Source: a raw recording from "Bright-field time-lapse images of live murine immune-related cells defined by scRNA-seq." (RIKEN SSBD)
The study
Single live mouse cells were filmed in bright field, then isolated by an automated cell picker and profiled by single-cell RNA sequencing, which gave each cell its type. One set covers three cell lines (T cell, leukemia, hematopoietic progenitor), the other primary blood CD4+ T, CD8+ T and B cells. The collection pairs label-free movies with a type for each cell.

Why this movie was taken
It is one recording of many, not chosen for any event. It shows one cell typed as the T cell line, apparently imaged in a mixture of the three lines (inferred from the file name). Greyscale transmitted light, Nikon Ti2-E, 20x objective, one focal plane; no fluorescent marker, so brightness is optical contrast and depends on focus. 30 frames, 1 min apart, 0 to 29 min. The field is 32 x 32 µm, enlarged 4x to 0.08 µm per pixel, with fixed contrast. The crop appears re-centred on the cell in each frame, so travel cannot be read. No treatment or control is recorded; medium, temperature and substrate are unknown.
Question the movie can be used to address: what do the outline, size, surface and internal texture of this cell look like over 29 min, and do they change?

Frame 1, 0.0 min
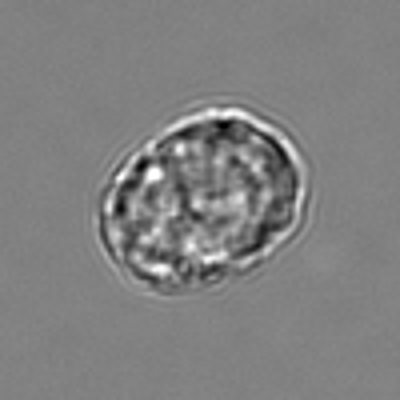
This is a single mouse T-line cell, a proliferating lymphocyte typed afterwards by its transcriptome. In lymphoid cells generally, a large nucleus leaves a thin layer of cytoplasm packed with mitochondria, vesicles and sometimes lipid droplets. Beneath the plasma membrane, an actin-myosin cortex sets the outline: even tension keeps a suspended cell round, while local actin assembly or cortical weakening pushes out ruffles, blebs or a leading edge. With no label or stimulus, the recording asks how much this surface and interior reorganise spontaneously over half an hour, and whether that behaviour could accompany an RNA-defined identity.

At the start the cell is intact and mildly polarised in shape, an oval of roughly 17 by 13 µm. That is much larger than a resting blood T cell and fits a growing, cycling line. A continuous, sharply refracting border argues against rupture, and no long protrusion or uropod is visible. The margin is slightly angular, with small rounded structures along the lower edge that may be vesicles or shallow membrane folds. The interior is coarsely granular; a few compact, highly refractile bodies near the periphery are probably vesicles or lipid droplets. A smoother rounded region off-centre, toward the broader end, could be the nucleus, but its envelope cannot be traced confidently. Neither condensed chromosomes nor a division furrow is evident.

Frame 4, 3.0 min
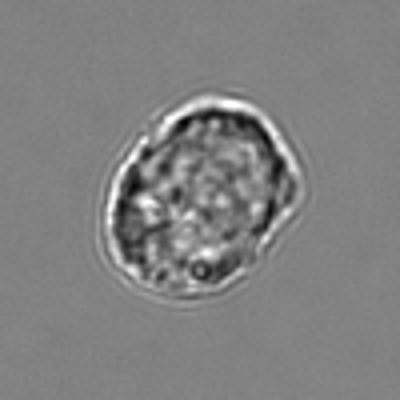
The T-line cell is remodelling its cortex within minutes while staying intact. The oval becomes rounder by 2 min, when small beads stud one flank. By 3 min those beads are no longer distinct, and a shallow notch there borders a smooth dome. On the opposite flank, slightly indented at 1 min, a low, angular lobe now projects beyond a dark inner boundary. The lobe has few granules, so it could be a bleb, where pressure lifts membrane off a weakened cortex, or a small actin-driven ruffle; one frame cannot separate them. The outline's overall size changes little, which favours local redistribution over swelling.

A ring-like body about 1.5 µm across persists near the lower margin, supporting a vesicle or droplet there rather than a transient fold. Between 1 and 3 min it moves about 1.4 µm round the margin, in the same direction as the cell's long axis, which swings by about 20°. Interior and outline moving together suggest that the whole cell, probably only loosely attached, is turning in the image plane; drifting medium or its own cortex could drive this. Most other granules cannot be matched minute to minute, probably through organelle movement, turning or focus.

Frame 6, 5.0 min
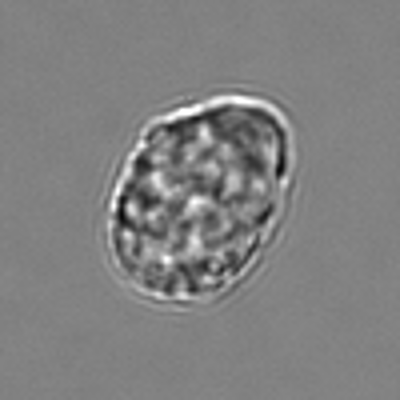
The T-line cell keeps relocating its protrusions rather than extending one stable front. The angular lobe seen at 3 min has largely flattened into a blunt shoulder by 4 min, when a thin, finely granular rim bulges beyond an inner boundary at the opposite, lower pole. By 5 min that pole is smoothly rounded again, and the cell is a longer oval, about 18 by 13 µm, ending in a smooth, relatively granule-poor cap just around the margin from the former lobe.

Turnover within a minute or so fits blebs, which in other cells expand in 10 to 30 s and are pulled back over 1 to 2 min as the cortex reassembles [PMC4632591], and the cap's smooth curve leans that way; actin-driven ruffling remains possible. The cap could also be the start of polarisation, but it has been seen in only one frame.

The ring-like body moves another 1.2 µm round the margin from 3 to 5 min, as the long axis swings a further 10° the same way. Since the start both have turned by about 30°, so the body keeps its place in the cell while the cell turns in the image plane. The lobe and the cap lie too far apart for this turn to have carried one into the other. The coarser interior at 5 min may partly reflect focus.

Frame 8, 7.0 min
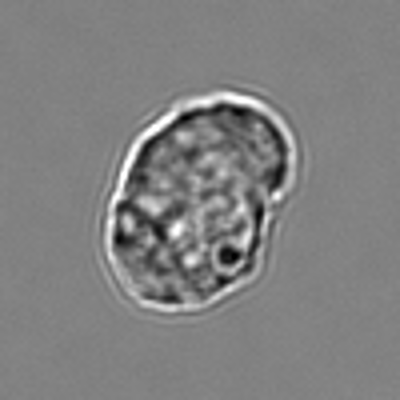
The T-line cell now keeps one protrusion instead of replacing it, which weakens my earlier view that its fronts simply come and go. The cap first seen at 5 min persists and fills out into a broad, rounded lobe, while the flank beside it tightens into a notch at 6 min that is sharper at 7 min. Fine texture inside the lobe means cytoplasm has probably entered it. A stable lobe behind a narrowed neck suggests polarisation: in migrating lymphocytes, actin assembly or pressure drives the front while actomyosin tightens the cortex behind it. A large bleb could look similar, and the re-centred crop hides any travel. The opposite flank is only slightly dented, so this is not convincing as a division furrow.

The ring-like body near the other end becomes a dark spot with a pale halo by 7 min. That reversal fits a droplet or vesicle shifting through focus, though a neighbouring or enlarging vacuole is possible. It moves about 1.4 µm although the long axis hardly turns, so it is probably shifting within the cell as well. The projected area rises by 5 to 8% from 5 to 7 min as the cell lengthens to about 18.5 by 13 µm. A slight change in flattening or focus could account for that, so true swelling is not shown.

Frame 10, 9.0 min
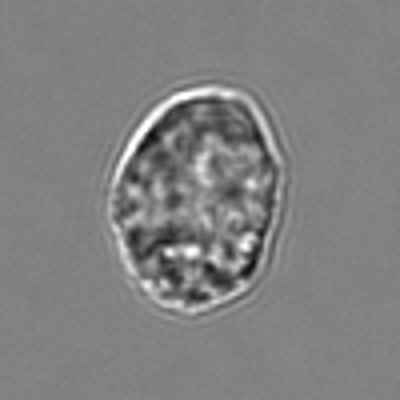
The T-line cell resolves its necked lobe into a smooth oval within two minutes, so the notch was not a lasting constriction and a division furrow is now still less likely. At 8 min the lobe has broken up into a broad dome and a small angular bump, with a shallower notch, while a pale, granule-poor rim bulges from the opposite pole, much like the one at 4 min. By 9 min both have gone, leaving only a faint shoulder. Cortical tension probably evened out as actin reassembled under the bulging membrane and cytoplasm flowed back. The long axis and the granules swing together by about 20° over these two minutes, so the cell is still turning in the image plane; that alone would not erase a notch, though an added tilt could hide it.

My 7 min reading of a stable, polarised lobe was too strong: it lasted only a few minutes. Some front-rear order may remain, since a smoother cap lies near the former lobe and refractile granules cluster toward the other end, as organelles often do at the rear of polarised lymphocytes. A weaker bias of granules toward that same end is present from the first frame and has turned with the cell. The ring-like body shrinks to a small ring at 8 min and cannot be identified confidently at 9 min, probably through movement or focus.

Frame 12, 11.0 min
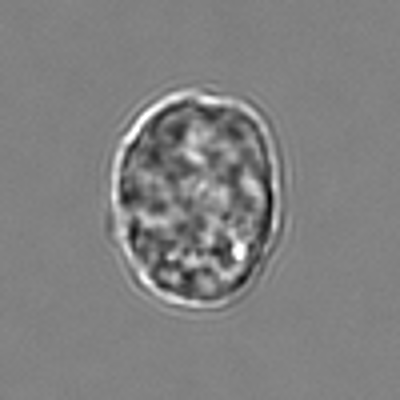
The T-line cell makes one more brief protrusion and then relaxes to a smooth oval. At 10 min one flank juts into an angular corner over a granule-poor wedge, with a flattened edge running from it toward the granule-rich end. By 11 min the corner has gone, leaving a thin rim on that flank and a slight dent at the opposite pole. A small ruffle or bleb, pulled back as the cortex regained tension, probably explains this.

A refractile body beside that flank stays within about 1 µm of its place from 9 to 11 min, arguing against a large roll and favouring local cortical change. It becomes compact and very bright, which could mean a droplet or vesicle entering focus, or several overlapping.

Granules still gather at this end, so the interior seems more stably ordered than the surface. The former cap, however, is now textured and dented, which weakens my case for it as a cell front.

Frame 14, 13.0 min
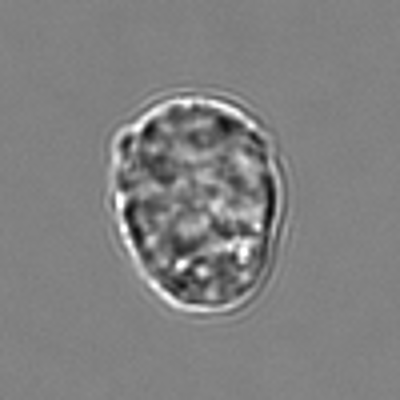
The T-line cell pushes out a new local protrusion while its organelle-rich end stays in place. At 12 min the flank opposite the bright refractile body is nearly smooth, and the other flank has a shallow notch near the former cap. By 13 min a low lobe about 5 µm long bulges from the smooth flank, set off from the cell body by a dark inner boundary, while the notch has softened into a shoulder.

Emergence within a minute fits a bleb lifting off weakened cortex. Fine texture inside suggests some cytoplasm has entered, though an actin ruffle remains possible. Overall size holds near 17 by 13 µm, again favouring redistribution over swelling.

The refractile body stays within about 0.5 µm through 13 min, so the lobe is unlikely to be a product of rolling. More compact bright bodies now appear beside it, probably vesicles or droplets gathering or coming into focus. This end narrows slightly, strengthening the case for internal polarity, but not for directed migration.

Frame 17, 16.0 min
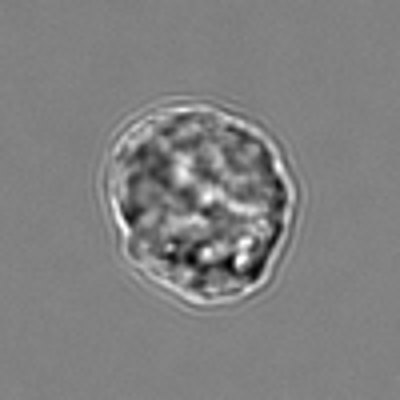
The T-line cell gives up its elongated shape while keeping its organelle-rich end. The lobe seen at 13 min merges into an angular corner by 14 min, as a thin rim briefly bulges from the organelle-rich pole. At 15 min the border along the lobe's flank becomes faint and broken, probably a thin ruffle or membrane out of focus. Most of the rounding comes between 15 and 16 min, leaving the cell about 16 by 14 µm. Shorter but wider, with similar projected area, it has probably redistributed cytoplasm as cortical tension evened out; a slight tilt could also contribute.

New granule-poor rims border the former lobe and the organelle-rich pole at 16 min, with a shallow notch between them, so cortical remodelling continues at several sites. The refractile bodies remain clustered just inside that pole, although individual ones change brightness and spacing. From 11 to 16 min the long axis swings by nearly 30° while this cluster hardly moves round the cell. Unlike the turn of the first 9 min, in which outline and interior moved together, this is probably the outline being reshaped over a nearly stationary interior. The taper I used at 13 min to support polarity was transient; the persistent organelle cluster is the better evidence.

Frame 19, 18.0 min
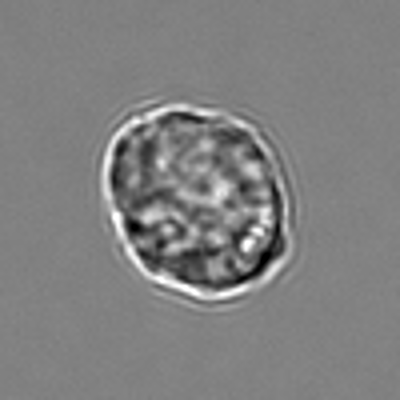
The T-line cell clears one protrusion and starts another beside its organelle cluster, so its cortex is still remodelling site by site. By 17 min the thin rim along the former lobe has gone, while part of the rim at the organelle-rich pole has swollen into a low, rounded lobe between two notches. A minute later both notches have smoothed out, and a small angular bump projects from the neighbouring flank, with a dark wedge beneath it. Such quick replacement fits a bleb being retracted as actin and myosin rebuild the cortex; the pointed bump could equally be a small ruffle.

The bright bodies by that flank fade at 17 min, then reappear at 18 min as a short row within about 1 µm of the earlier pair. Loss and return in place suggest vesicles or droplets passing through focus, supporting a lasting cluster, although individual bodies cannot be matched. A ring-like body across the pole resembles the earlier one, but its identity is uncertain. Overall size barely changes.

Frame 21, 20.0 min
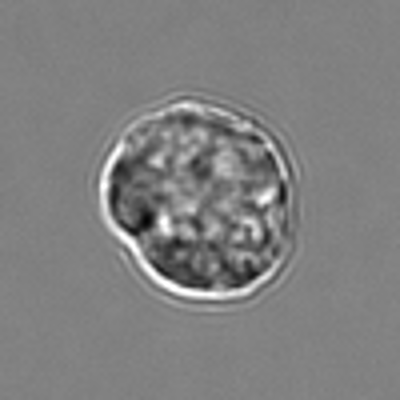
The T-line cell draws in its bump and then tightens a different stretch of cortex into a notch. By 19 min the bump beside the organelle cluster has smoothed away, while a small step appears near the former cap and the flank across from the cluster flattens. By 20 min the step has gone and that flattened flank has folded inward, setting off a rounded shoulder. Local actomyosin contraction, or bulging of the cortex on either side, could produce this. The far side stays convex, so it is not a division furrow. Thin, finely textured rims also border the margin away from the notch, probably shallow blebs or ruffles. Overall size again barely changes.

The row of bright bodies breaks up at 19 min. By 20 min one bright body lies farther along the flank and a curved pale structure occupies the old site, through organelle movement, focus or a slight roll. The region stays granular, but the compact cluster looks less durable than I suggested at 18 min.

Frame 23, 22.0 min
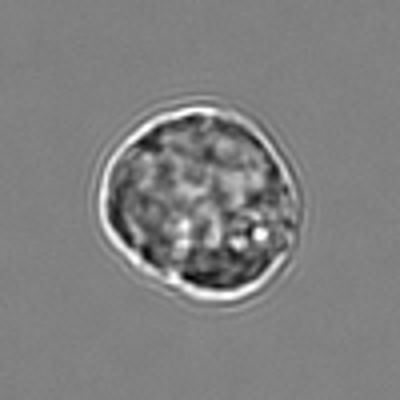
The T-line cell relaxes its notch into a nearly smooth, round outline within two minutes, further evidence that these inward folds are short-lived cortical changes. By 21 min the fold has opened into an almost straight flank, while a shallow dent appears on the opposite side and a thin, granule-poor rim lifts between them. By 22 min the dent and rim are gone, leaving only a small refractile kink near the former notch, possibly residual folded membrane. Tension has probably evened out along the cortex; overall size is unchanged.

The margin over the organelle-rich flank is faint and broken at both 21 and 22 min, perhaps a thin ruffle or bleb, though membrane leaving focus would look the same. Just inside it, a bright body reappears at 21 min and two compact ones lie there at 22 min. Their return near the earlier site means I downgraded the cluster too far at 20 min: the region seems to persist, although its individual vesicles or droplets shift or pass through focus. A slight tilt could contribute.

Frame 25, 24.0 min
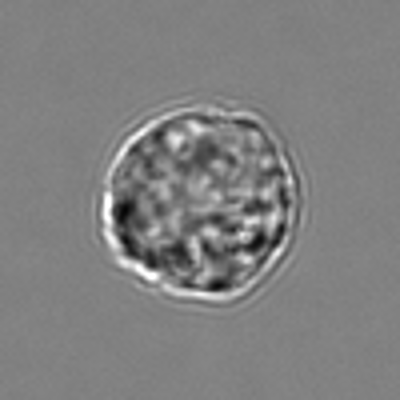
The T-line cell stays nearly round, about 15 µm across, but wrinkles its cortex in several places instead of pushing out one large lobe. The small kink beside the former notch gives way to a refractile fold a few micrometres farther along the margin at 23 min, then to a short scalloped stretch at 24 min. This could be slack membrane gathering over a contracting cortex, or small ruffles. Away from the folds, a low, granule-poor shoulder with a dark inner boundary stands out by 24 min, probably a shallow bleb, and the flank below the organelle-rich region flattens.

The margin over that region, faint and broken at 22 min, is continuous again by 23 min, so any gap was membrane out of focus or a brief ruffle, not rupture. Just inside, the two compact bodies become a bent bright bar, then pale patches and streaks at 24 min. Vesicles or droplets probably moved or left focus; whether the cluster itself has dispersed is unclear.

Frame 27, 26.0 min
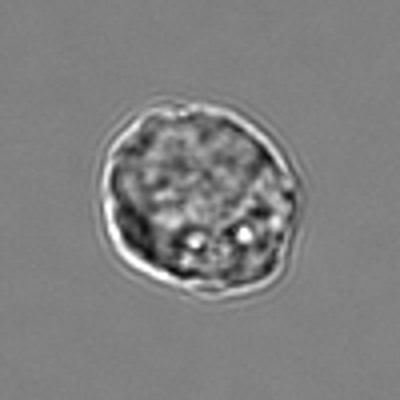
The T-line cell still has its organelle-rich side: the cluster I could not follow at 24 min had most likely left focus rather than dispersed. By 25 min four compact refractile bodies form a shallow arc there. At 26 min two stand out with dark surrounds, each within about 1 µm of a body in that arc, so they are probably the same vesicles or droplets, with neighbours moving or defocusing. They border a rounded, more evenly textured region that fills much of the opposite side by 26 min. This is probably the nucleus crowding organelles into the thicker cytoplasm beside it, though no envelope can be traced and a slight tilt could alter the view.

The cortex meanwhile moves its folds. The scalloped stretch smooths into a straight flank at 25 min and a convex one at 26 min, while small refractile puckers appear at the pole opposite the cluster. Beside the cluster, the margin dents above a blunt lobe by 26 min, perhaps a bleb or local contraction. The cell also begins to lengthen again, from nearly circular at 24 min to about 16 by 14 µm at 26 min, roughly along the line through the cluster. Projected area holds steady, so this is redistribution rather than growth.

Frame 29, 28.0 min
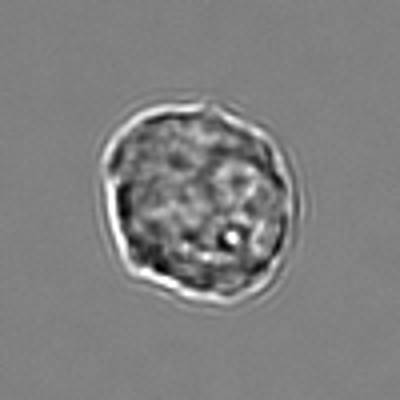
The T-line cell keeps one refractile body in place while the cortex over it smooths and tightens elsewhere. That body stays bright and dark-rimmed throughout, hardly moving by 27 min and then shifting nearly 1 µm by 28 min, so it is probably a single vesicle or droplet, and the organelle-rich side persists. Its partner fades and a pale streak lies between them, shifting the same way. From 27 to 28 min the long axis and the interior granules turn together by about 10°, opposite to the turn of the first minutes, so the cell has probably swung as a whole rather than moved these bodies independently.

The dent and blunt lobe beside the cluster even out by 27 min, when flat facets and corners form around much of the margin, probably cortex under uneven tension. By 28 min the opposite pole has rounded, leaving a small nick there, a shallow notch on the neighbouring flank and a new corner below it. Overall size barely changes.

The rounded region I took for the nucleus is less distinct, and pale patches now encroach on its edge, so its outline remains uncertain. A dark spot inside it holds its place from 27 to 28 min, possibly a nucleolus.

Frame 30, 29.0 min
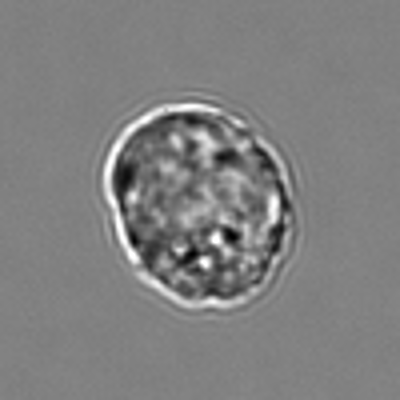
The T-line cell ends the recording still intact and moving its cortical folds. The nick at the pole opposite the organelle cluster and the corner on the neighbouring flank have smoothed out within a minute. The notch between them has gone too, and a shallower dent lies about 3 µm farther round that flank, while another small dent sits in the margin near the cluster. This again fits local cortical tightening and relaxation.

Three refractile bodies remain on the organelle-rich side. The outline and interior turn by about another 10° in the same sense as a minute ago. That would account for about half of the 1.3 µm by which the brightest body has probably moved; the rest could be independent vesicle or droplet movement, or tilt. The dark spot I suggested was a nucleolus is no longer distinct, so that identification now looks unsupported.

Over 29 min, the cell goes from an oval to a nearly circular outline about 15 µm across at 24 min, then lengthens again to about 16.5 by 14 µm. It shows no clear swelling, division or lasting front. Its surface turns over within minutes, while its organelle-rich side is more persistent. One cell cannot show whether this behaviour is typical of its RNA-defined type.

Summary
This T-line cell keeps its projected area within about a tenth while its actin-myosin cortex and membrane are continually remodelled. Local weakening or actin assembly probably raises blebs or ruffles, and restored tension pulls them back; without labels, the two cannot be told apart. The cell starts as an oval of about 17 by 13 µm and turns in the image plane by roughly 50° in the first 9 min, interior and outline together. Small bumps and rims come and go within a minute or two throughout. One cap lasts longer, appearing at 5 min, gaining a neck by 7 min and resolving by 9 min, so it was neither a lasting front nor a division furrow. Another lobe rises at 13 min, and the cell rounds to about 16 by 14 µm by 16 min. A fold forms at 20 min and relaxes by 22 min. The cell is nearly circular at 24 min, then lengthens again to about 16.5 by 14 µm by 29 min. Refractile vesicles or droplets stay mostly on one side, most clearly from 9 min, though individuals move or leave focus. The cell remains intact, without clear swelling or division.

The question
Partly answered. The outline changes from oval (0 and 9 min) to rounder (16 min) and nearly circular (24 min), then lengthens again (29 min). Projected area is highest at about 7 to 8 min, some 10% above the start; volume cannot be measured in one plane. The surface clearly changes: the notched lobe at 7 min is gone by 9 min, the fold at 20 min by 22 min, and small dents remain at 29 min. The interior is granular throughout, with refractile bodies on one side at 9, 16 and 29 min; at 24 min they are indistinct, probably out of focus. Nuclear boundaries, organelle identities and travel remain unresolved. Any link to T-line identity is also open: among three other T-line cells in the collection, one stays almost circular throughout and two keep changing their lobes.

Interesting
1. The organelle-rich side outlasts nearly every surface feature. A weaker granule bias toward the same end is present from the start and turns with the cell. The nucleus may crowd organelles to one side, or a centrosome may gather them there. I am fairly confident of the asymmetry, but not of its cause. Live nuclear, mitochondrial, lipid and centrosome markers in z-stacks would test this. Nocodazole would help only with RhoA signalling controlled, since in T cells it also activates RhoA and increases blebbing [PMC2808253].

2. The outline's long axis swings by about 100° in 19 min. A ring-like body and the granules follow it for the first 8 to 9 min, as if the whole cell turns; from 9 to 19 min it swings on by nearly 50° while the organelle-rich side hardly moves. The second phase is probably the cortex reshaping over a steadier interior. Confidence is moderate for the first phase and low to moderate for the second, because tilt could contribute. Drifting medium, loose adhesion or cortical flow could drive either; uncropped movies with surface beads and a myosin reporter would separate them.

3. Thin rims bulge at or near the organelle-rich pole at 4, 8, 14 and 16 to 17 min, suggesting locally weak cortex. The pole had moved round with the turning cell between the first two, so the site is not simply fixed in the dish. Confidence is low. Actin and membrane labels would distinguish blebs from ruffles, and myosin inhibition would test the mechanism; reducing Arp2/3 activity would itself provoke blebbing in T cells [PMC7028084], so it would need care.

